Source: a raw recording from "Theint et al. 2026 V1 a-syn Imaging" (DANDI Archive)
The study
Lewy body dementias involve alpha-synuclein aggregates in cortical neurons and impaired visual perception. Thy1-jRGECO1a mice received alpha-synuclein pre-formed fibrils, which seed aggregates, or a control solution in primary visual cortex (V1), and were imaged awake through a cranial window over the following months.

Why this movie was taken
It is one of many recordings collected to compare spontaneous and visually evoked activity. Mouse 122, awake and head-fixed, 8 months after injection; the file does not say which injection. Two-photon imaging 103 µm deep in V1. jRGECO1a brightens when neurons and their processes fire; it does not report aggregates. Left: fluorescence. Right: the same field as dF/F above each pixel's 30th percentile, black 0% to white +60%, smoothed, dim pixels damped; faint flickering grain is photon noise. By protocol, gratings in one of 8 directions were shown to the opposite eye for 1 s, with 3 s gray between; onsets and directions are not in the file. The clip covers 59.6 s of a longer recording: 150 frames, 0.4 s apart, each averaging 4 raw frames (10 Hz). Pixels 1.1 µm. Frames were rigidly aligned; motion in depth remains and bleaching is uncorrected. The picture may be rotated or mirrored.

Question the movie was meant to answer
What activity, if any, occurs in this V1 field during grating viewing, where and when?

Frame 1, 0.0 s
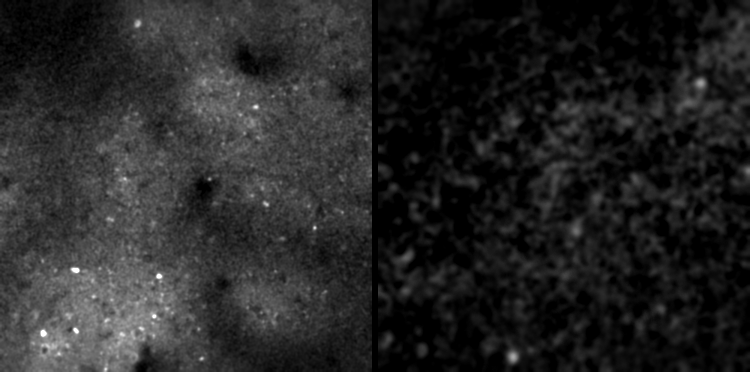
This field is a sheet of superficial V1, about 0.4 mm across and near the layer 1/layer 2 border, where apical dendrites of deeper pyramidal cells meet local and long-range axons. The Thy1 promoter puts jRGECO1a mainly into excitatory neurons. When they spike or receive strong dendritic input, calcium enters through voltage-gated channels and NMDA receptors, and the sensor brightens within tens to hundreds of milliseconds, then fades as calcium is pumped out, with a half-decay of only about 0.11 to 0.18 s in V1 of anesthetized Thy1-jRGECO1a mice [PMC6181368]. In healthy V1, gratings drive direction-tuned subsets of cells through thalamic and recurrent input, while running and arousal shift the whole network. The experiment asks whether seeded alpha-synuclein alters this balance, though this mouse's injection is unknown.

At present the network is mostly quiet. Diffuse neuropil dominates the fluorescence, with few clear cell bodies, and the dark patches are probably blood vessels or their shadows. The compact bright puncta are probably sensor accumulated in lysosomes, which is known in these lines [PMC6181368], or lipofuscin, since they are largely absent from the dF/F map; they cannot be read as aggregates. Only a few small spots rise modestly above baseline, perhaps dendrites or boutons with residual calcium, along with a faint haze toward one corner. The dim branched streak in the close-up could be a dendrite, but is barely above noise.

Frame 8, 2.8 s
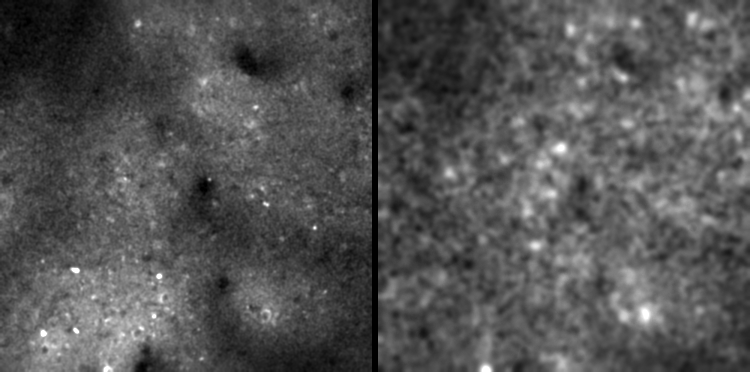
The network moves from sparse firing to a shared, field-wide activation. First, scattered cells brighten one by one. At 0.8 s a cell near one corner shows a calcium rise, dims, and is bright again at 2.4 s, while a different handful is active at 1.6 s. Then the neuropil begins to rise at 2.4 s and by 2.8 s has climbed to about 24% above baseline. The dim corner and the vessels rise by a similar fraction, probably through light from surrounding neuropil, so no part of the field is clearly spared. Several cells stand out above it.

That near-simultaneous rise probably reflects many axons and dendrites receiving common input, either from a grating or from a change in arousal or movement; one event without stimulus times cannot separate these. Vessels stay in place and the stable puncta keep their brightness, so a shift of the tissue or of depth is unlikely to be the main cause.

At least two active spots match rings in the fluorescence, as expected of somata whose nuclei exclude the sensor, so this plane reaches upper layer 2 cell bodies, not just the dendrites or boutons I suggested earlier.

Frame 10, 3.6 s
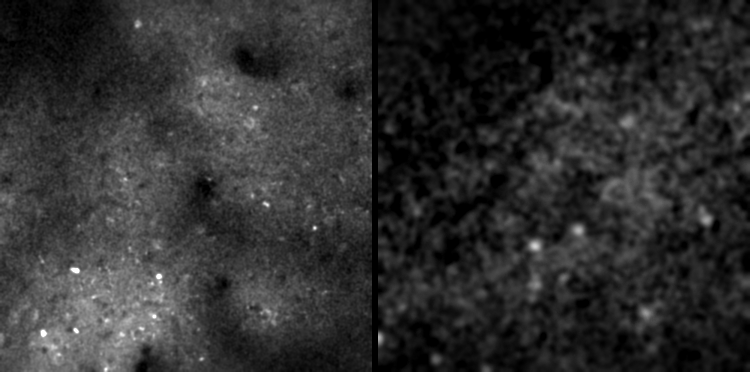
The shared activation holds through 3.2 s, then collapses by 3.6 s, when the neuropil has lost about two thirds of its rise. Synchronous axonal and dendritic activity probably ended, letting pumps clear calcium. A drop this size within one 0.4 s step is expected of this sensor, whose half-decay in V1 of anesthetized Thy1-jRGECO1a mice is about 0.11 to 0.18 s [PMC6181368]. The stable puncta keep their brightness through the rise and fall, so depth movement probably contributes little.

Individual cells keep their own timing, which a shift of the whole plane explains less well. The strong low-field cell at 2.8 s dims over two frames, as expected after a burst, while another peaks only at 3.2 s. Its neighbour outlasts the neuropil event. Near the central vessel, two compact sources remain bright at 3.6 s: one already active at 2.4 to 2.8 s, the other bright on and off since the clip began and only masked while the neuropil was high. Sparse, staggered firing therefore probably persists, but without onset times it cannot be assigned to a grating.

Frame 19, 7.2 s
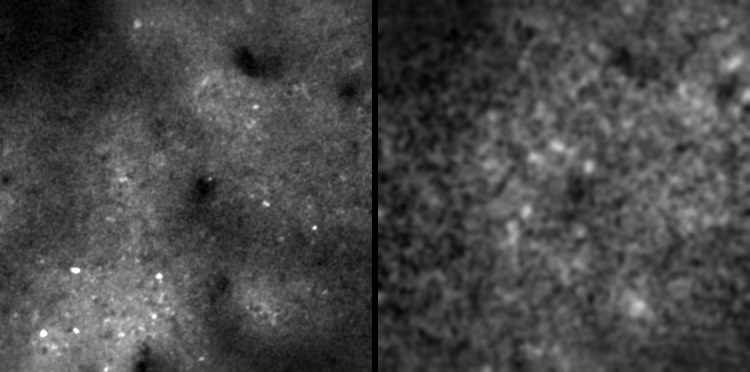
The network settles into sparse firing, then a second shared activation begins. Neuropil falls further by 4.0 s, so some calcium was still clearing at 3.6 s. Near the central vessel, one 3.6 s source is gone by 4.0 s. Its neighbour stays bright through 5.6 s and weakens by 6.4 s without disappearing; repeated spiking or a body that is simply bright in this plane could explain such a lasting signal. Another cell emerges at 4.0 s, peaks around 4.8 s and is gone by 6.0 s. Neuropil rises to about 11% at 4.8 s and is quiet by 6.0 s, while a spot at the field's edge brightens strongly at 6.4 s.

Neuropil climbs broadly from 6.8 s and reaches about 19% by 7.2 s, with a different cluster of cells active around the vessel. Starting about 4 s after the first, this event fits the grating cycle and perhaps a differently tuned subset, but two events cannot establish locking. Softened fine structure in the fluorescence leaves some depth movement possible.

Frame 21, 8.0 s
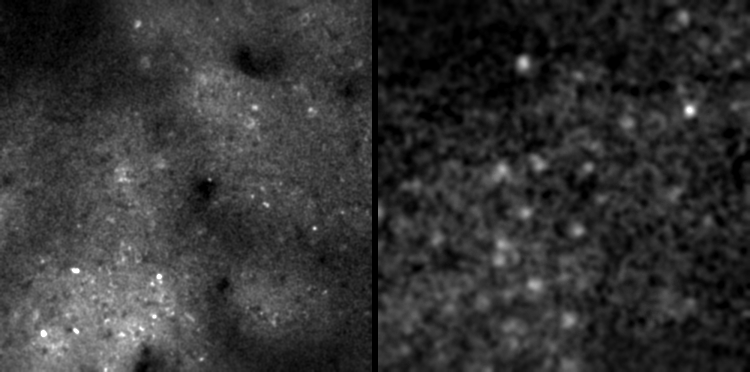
The second shared activation breaks up into discrete firing. At 7.6 s the neuropil is still raised over most of the field, but more compact sources now stand out: several beside the upper vessel, others around the central vessel. By 8.0 s the neuropil has dropped sharply, more completely in the upper field than in the lower, leaving a scattered set of active cells.

Their timing differs. The cell beside the central vessel is already active at 7.2 s, peaks at 7.6 s and is fading by 8.0 s. A cell toward the opposite edge appears at 7.6 s and becomes the brightest by 8.0 s, while the low-field source seen at 7.2 s is gone. Neuropil leading many somata would fit shared input that recruits a subset to spike.

The rapid neuropil drop again comes with sharper fine structure in the fluorescence, so return from a depth shift may contribute. The pair by the upper vessel, bright only at 7.6 s, could be either brief firing or motion.

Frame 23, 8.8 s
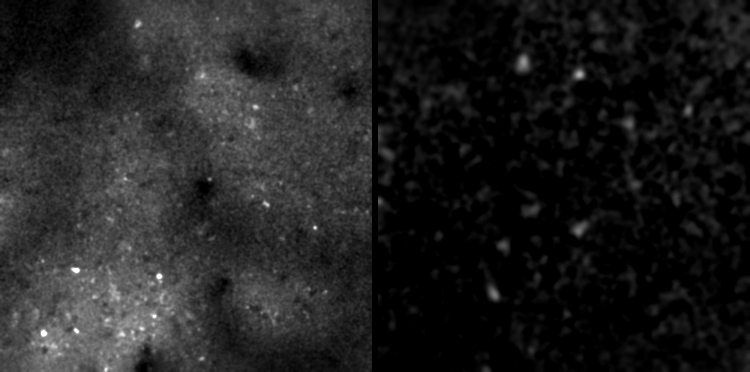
The second shared activation finishes fading, and the network returns to sparse firing. Neuropil falls again by 8.4 s and is near or below baseline across the lower field by 8.8 s. Spread over about 1.2 s since 7.6 s, this decline is slower than the sensor's own decay, so axonal and dendritic input probably wanes gradually rather than stopping at once.

Cells leave the event at different rates. The cell near the far edge, brightest at 8.0 s, dims stepwise to a faint trace, as expected after a burst ends. The upper cell fades only slightly, probably because it keeps spiking, while a neighbour beside the upper vessel appears at 8.4 s and stays active, after the shared input has mostly gone.

By 8.8 s a teardrop-shaped source with a faint tail appears in the lower field, perhaps a soma or dendrite with its process. The stable puncta are at full brightness then, which makes a shift in plane an unlikely cause.

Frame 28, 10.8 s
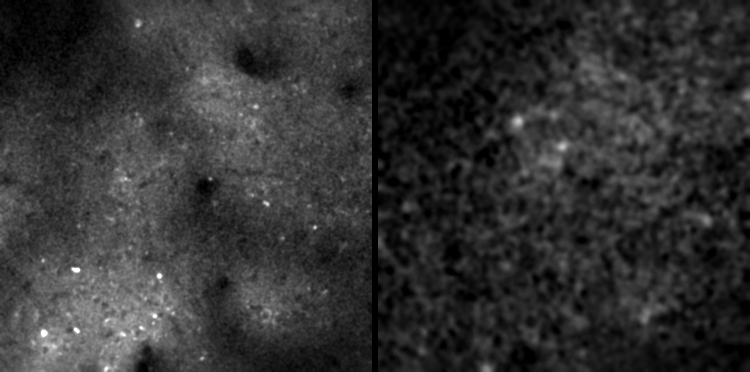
The network falls to its quietest state so far, then a third shared activation begins. By 9.2 s the upper cell has faded to a trace, and its neighbour and the teardrop source are gone. Losing several sources in one 0.4 s step is compatible with this sensor's fast decay once spiking stops, and the stable puncta stay bright, so the cells probably fell silent. Two other cells light up in the mid-field at 9.2 s, one matching a rounded soma in the fluorescence. That soma is gone by 9.6 s, while its partner leaves only a faint trace.

After the near-silence at 10.0 s, neuropil edges up at 10.4 s in the upper field, then rises broadly by 10.8 s to about 9% above baseline, with compact sources between the upper and central vessels. Coming about 4 s after the start of the second, this event strengthens the case for grating-driven input to a different subset of cells. Without onset times, locking remains unproven, and slight dimming of some stable puncta keeps depth movement possible.

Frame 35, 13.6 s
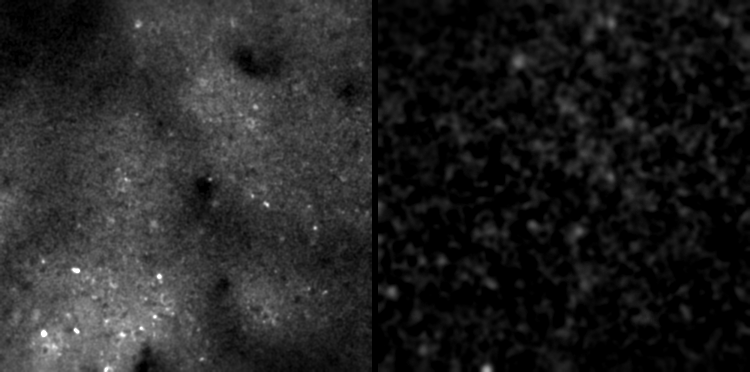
The third shared activation ends quickly, and after scattered firing V1 passes through a larger, unscheduled one before near-quiet. By 11.2 s the raised neuropil has narrowed mainly to the upper field, where the cell left of the central cluster brightens further and others join around it, as if broad input has left a local group active. Most of that group has faded by 11.6 s. Firing then passes to other cells: one near the mid-field appears at 11.6 s and is still active at 12.0 s, when another stands out above it.

Neuropil then climbs across the field, from about 7% at 12.0 s to 14% at 12.4 s and back to 7% at 12.8 s, exceeding the third event. The stable puncta stay bright, so movement in depth is unlikely to have produced it. It starts only about 1.6 s after the third event and falls between the roughly 4 s onsets, so spontaneous or arousal-linked input probably adds to any grating drive.

A bright source near the far side at 12.8 s is gone by 13.2 s, as this sensor's fast decay allows after a burst. The bottom-edge spot overlies a stable punctum, so motion probably explains its reappearance.

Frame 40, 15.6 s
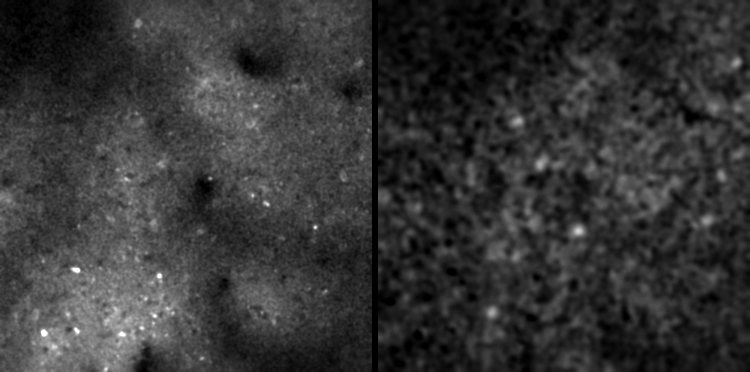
V1 enters another shared activation after a brief lull. Neuropil is low at 14.4 s, darkest on the side away from the active mid-field, then rises across most of the field to about 9% by 14.8 s and stays raised through 15.6 s. It is weaker but more sustained than the collapse-prone first event. Four onsets about 4 s apart, at 2.8, 6.8, 10.8 and 14.8 s, now make grating-driven input the likeliest explanation for part of the activity, although stimulus times are missing, the 12.4 s event fell off that beat, and an arousal change recurring with each grating could contribute. The stable puncta are bright at 14.8 and 15.2 s, so the onset is not a depth artefact; they begin to dim only at 15.6 s.

One source near the central vessel, visible on and off since the clip began, strengthens gradually from 13.6 to 15.6 s, perhaps through spiking that grows with the shared input. Its fainter neighbour is lost as neuropil rises. An upper mid-field cell appears at 14.8 s and persists; another joins at 15.6 s. An elongated source seen only at 15.2 s could be brief firing.

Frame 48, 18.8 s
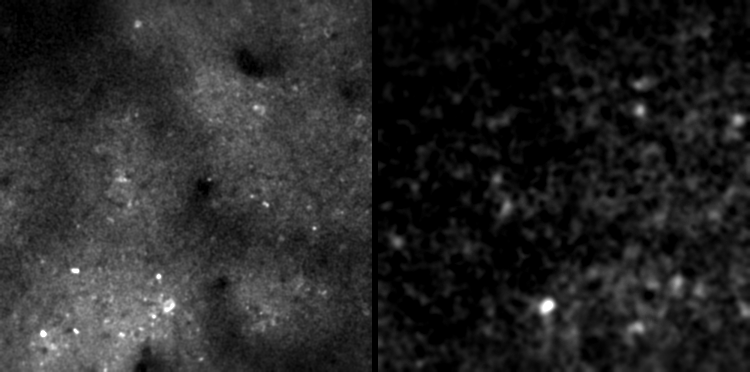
The activation gives way to local firing, then another comes early, during strong movement of the tissue. Neuropil eases by 16.0 s as a cluster on the near side of the central vessel lights up, including cells that fired together at 7.6 to 8.0 s; most of it has faded by 16.8 s, but one cell stays active into 17.6 s. Neuropil rises again to about 12% at 17.2 s and 16% at 17.6 s, with a different group of lower-field cells, then falls to about 5% by 18.8 s. Starting off the 4 s beat, and leaving the expected onset at 18.8 s without a rise, it points to spontaneous or arousal-linked drive besides any grating input.

The stable puncta dim by about a third at 17.6 s and nearly half at 18.0 s and smear sideways, so the mouse probably moved, and the size of this event is uncertain. The long-lasting source near the central vessel also disappears during this episode, more likely because the plane changed than because it fell silent.

The clearest neuron is a ring-shaped soma in the lower field: faint at 16.8 s, intense at 17.2 and 17.6 s, dim at 18.4 s, intense again at 18.8 s. A stable punctum about 40 µm away is equally bright at 17.2, 18.4 and 18.8 s, so two bursts of spiking explain this better than a plane shift. An upper soma bright at 17.6 s is still active at 18.4 and 18.8 s.

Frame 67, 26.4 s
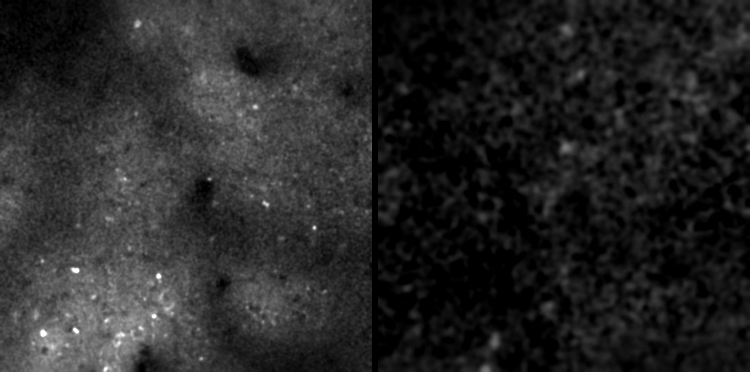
V1 falls into its deepest lull so far, then recovers through modest shared rises while one neuron bursts repeatedly. The diffuse neuropil signal drops to about 10% below baseline at 20.0 s and 16% at 20.4 s across the whole field, then returns to baseline by about 21.2 s. Stable puncta keep their full brightness throughout, so neither a depth shift nor a dimming of the image explains the fall. The ongoing activity of axons and dendrites probably lapsed, which implies that the usual baseline contains tonic activity.

Neuropil rises by about 9% at 22.8 s and again at 24.8 s. The first fits the roughly 4 s beat of the opening events, and three somata that were active at 2.8 s, one a clear ring in the lower far field, are active again then, as repeated visual drive would produce. The second falls off the beat.

The lower-field ring soma fades to a trace at 20.0 s and is lost at 21.2 s, as calcium clearance would predict. It is active again at 22.4 s, silent at 24.0 s, intense at 25.2 s and faint by 26.4 s. Its recurrent bursts without a large neuropil surge suggest selective synaptic drive or intrinsic excitability; tuning cannot be tested here. Another cell, near the field edge, is bright from 21.6 to 22.4 s and weaker at 24.0 s. The bottom-edge spots at 26.4 s overlie puncta, so motion may explain them.

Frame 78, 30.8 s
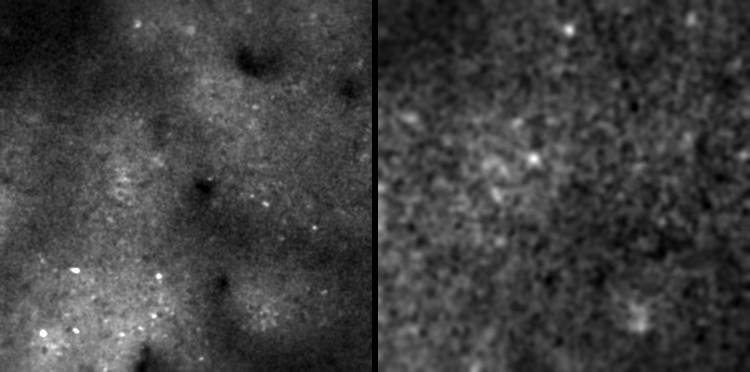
V1 passes through a wave of staggered firing on moderately raised neuropil, drops abruptly, then enters another broad activation. Neuropil recovers from about 4% below baseline at 26.0 s to 8% above it at 26.8 s, on the roughly 4 s beat, and stays raised to 28.4 s. A rounded soma on the near side of the central vessel is intense at 27.2 s and still active at 28.0 s, when several neighbours are active with it, including a cell beside the bright lower-field puncta. By 28.8 s most are lost, but that lower cell fades more slowly, as after a burst.

At 29.2 s the whole field falls to about 9% below baseline within 0.4 s and recovers by 29.6 s. The stable puncta keep their brightness, so the image as a whole did not dim; a brief lapse of the tonic activity in axons and dendrites fits better, and this sensor decays fast enough to follow it.

By 30.0 s one upper mid-field cell, faint at 28.0 s, fires strongly, then dims. Neuropil is broadly raised at 30.8 s, by about 16%, most on the near side of the central vessel, with a new active cell there and another strengthening in the lower field. The timing again fits the 4 s beat, so grating-driven input probably contributes, but softened detail and slightly dimmer puncta also indicate some movement. The upper cell active at 27.2 s brightens again and appears in the fluorescence, supporting renewed firing.

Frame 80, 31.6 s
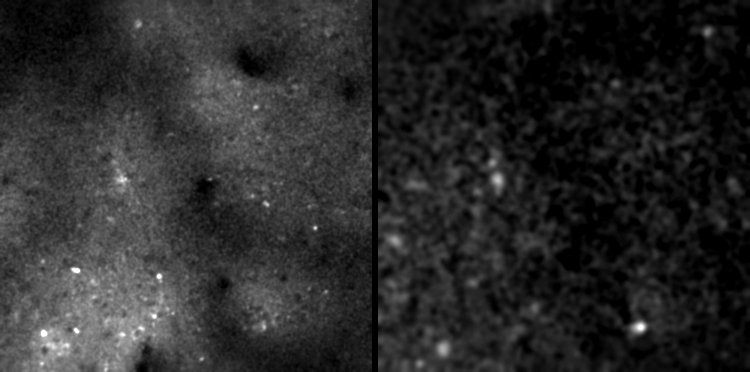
The broad activation collapses in two steps, leaving a few strongly active neurons. At 31.2 s neuropil falls mainly on the far side of the central vessel while staying raised around an active group on the near side; by 31.6 s that has mostly faded too. Shared input is probably waning, at a pace the sensor can follow without any change of plane.

Firing within the near-side group is staggered. The compact source seen at 30.8 s is gone by 31.2 s, when a neighbour about 50 µm away becomes intense. At 31.6 s the strongest source of the group lies about 20 µm from that one, matching a bright body with a thin streak in the fluorescence, perhaps a soma and its dendrite. The lower-field source, broad at 30.8 s and weak at 31.2 s, becomes intense and compact as neuropil falls, favouring a fresh burst.

The upper cell vanishes within one step, as the sensor's fast decay allows after a short burst.

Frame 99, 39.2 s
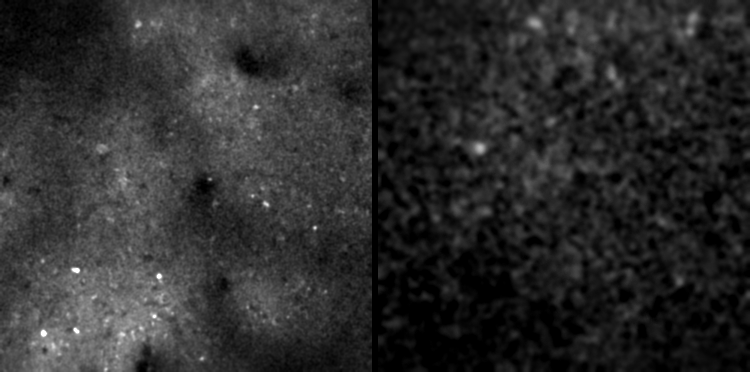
V1 alternates between sparse firing and two shared activations, with a shallow lull between them. The lower-field source is still active at 32.8 s beside a neighbour about 75 µm away. By 34.0 s it has faded and the neighbour is weaker, as expected when calcium clears after bursts; the first fires again, intensely, at 34.4 s.

Neuropil jumps from about 3% to 12% above baseline at 34.8 s and is still raised at 35.2 s with different cells active in the upper field. It rises again, to 7 or 8%, at 38.8 to 39.2 s. Stable puncta stay bright both times, so depth movement is unlikely to be the cause. Both onsets fall on the 4 s spacing of the opening events and of the rises at 22.8, 26.8 and 30.8 s, so the case for grating-driven input is now stronger than the early event at 17.6 s suggested.

Between them, neuropil drifts down to baseline, dipping about 4% below it only in the near-side lower field at 37.6 to 38.0 s. A slight tilt or less input could explain this. At 38.8 s three somata fire sharply: two on the far side, one high and one low in the field, which are gone by 39.2 s, and a rounded soma on the near side, the same one active at 27.2 to 28.0 s. That soma remains the strongest source at 39.2 s and is distinct in the fluorescence, supporting a fresh burst.

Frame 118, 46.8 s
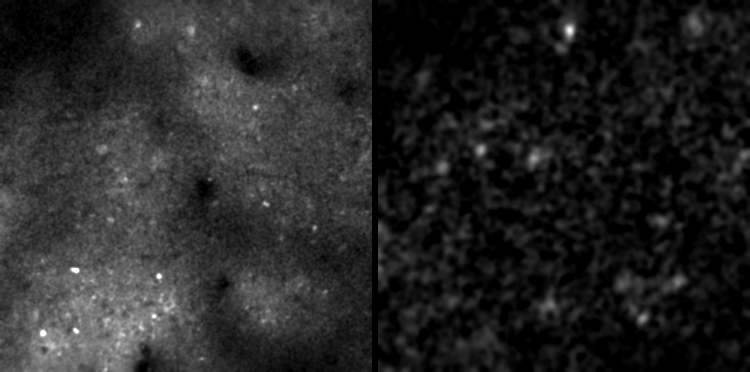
V1 passes into uneven, mostly one-sided activity. Neuropil drops by 40.4 s, when one cell in the lower far field is strongly active. It then rises at 40.8 and 41.2 s to about 14% above baseline on the near side of the central vessel but only 3 to 6% on the far side, where it falls about 9% below baseline by 42.0 s. Near-side neuropil is again the higher at 44.4 s. Regional input could contribute, but the broad, repeated side-to-side gradient and slightly dimmed puncta also fit a tilt of the tissue.

At 42.8 s, a moment that matches the earlier 4 s spacing, neuropil recovers across the field by about 10 points, from below baseline to 6% above it, and the ring soma in the lower far field brightens with it. That supports continued grating drive, although at 46.8 s the expected rise is barely visible.

The rounded soma from 39.2 s weakens by 40.4 s, is not distinct at 41.6 s, then recovers and is clearly active from 44.4 to 46.8 s, probably through renewed spiking. Two sources within about 50 µm join it at 44.4 s and are gone by 45.6 s, replaced by others, so its neighbours change while it persists. By 46.8 s an upper-field cell is brightest, the same one active at 27.2 and 30.8 s, and a compact body visible there in the fluorescence supports strong firing.

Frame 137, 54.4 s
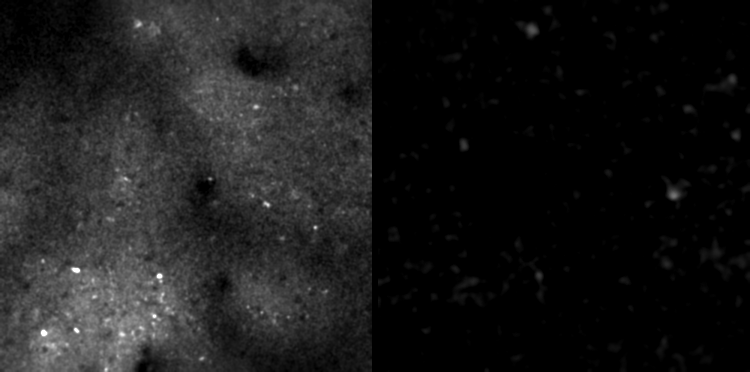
V1 passes from a lull with one-sided recovery through a broad activation into another lull. By 48.0 s neuropil on the far side of the central vessel falls below baseline while the near side stays close to it, and at 48.4 s the whole field is about 7% below. The near side then recovers first, rising to about 6% in its lower part by 49.2 s while the far side stays low. This repeats the earlier side-to-side gradient and still fits regional input or tissue tilt. From 50.4 to 51.6 s neuropil is raised across almost the whole field, peaking near 9% at 50.8 s, which falls on the 4 s beat and adds to the case for grating drive.

A cell beside the lower-field puncta fires strongly at 50.4 and 50.8 s and appears as a separate body in the fluorescence. It is weaker but present at 52.0 s, as after a burst. The rounded soma, lost at 48.0 s, is active again then, with a stronger neighbour.

At 53.2 s nearly the whole field is about 7% below baseline. The stable puncta are also somewhat dimmer than usual, so a slight depth change may add to waning input here. By 54.4 s a few cells fire against still-low neuropil; two match faint bodies in the fluorescence, supporting isolated firing.

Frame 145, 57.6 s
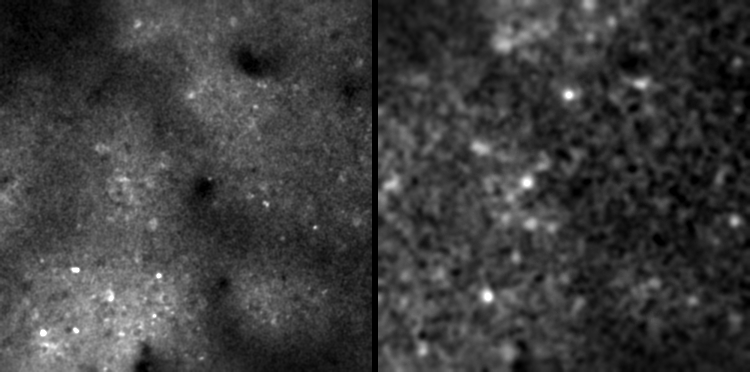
V1 climbs out of its lull through scattered firing into one of its stronger broad activations. Neuropil rises from about 4% below baseline to 3% above it at 54.8 s, a weak response on the 4 s beat. At 55.6 and 56.0 s the near side is lower than the far side by only about 1 to 2 points, the opposite of the gradient at 48.0 s but too small to interpret.

At 57.2 s neuropil rises broadly and a ring-shaped soma near the lower corner fires intensely, then nearly vanishes by 57.6 s, as this sensor's fast decay allows after a short burst. Three other cells, in the upper field, beside the central vessel and among the lower-field puncta, are weak at 57.2 s and intense at 57.6 s, as expected when shared input recruits cells to spike. Several puncta dim at 57.6 s, though, so a depth shift probably adds to this surge.

The 4 s rhythm predicts 54.8 and 58.8 s, so this larger event falls between, favouring an added spontaneous, arousal or movement component over grating drive alone.

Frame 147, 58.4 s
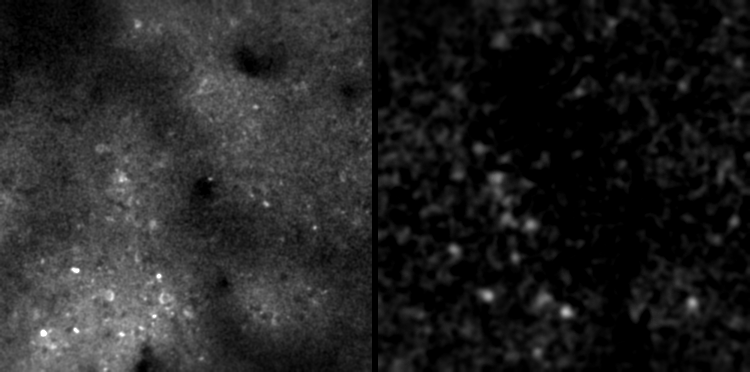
The broad activation collapses within about 0.8 s, leaving a few active neurons. By 58.0 s neuropil on the far side of the central vessel is back near baseline, while a cluster on the near side stays active. By 58.4 s that cluster is fading too. Shared input is probably waning, but the one-sided loss again allows tissue tilt.

The upper cell intense at 57.6 s is gone in one step, which fast calcium clearance after a short burst can explain. Within the near-side cluster, the brightest cell dims by 58.0 s as a neighbour about 40 µm away strengthens, which could be staggered firing or a slight plane shift. The soma among the lower-field puncta fades more slowly over both steps and is still visible as a ring when dim, so it probably kept spiking for a while before calcium cleared.

At 58.4 s two further lower-field sources appear and match ring-shaped or rounded somata in the fluorescence. Puncta are no brighter than at 58.0 s, so new firing is likelier than refocusing.

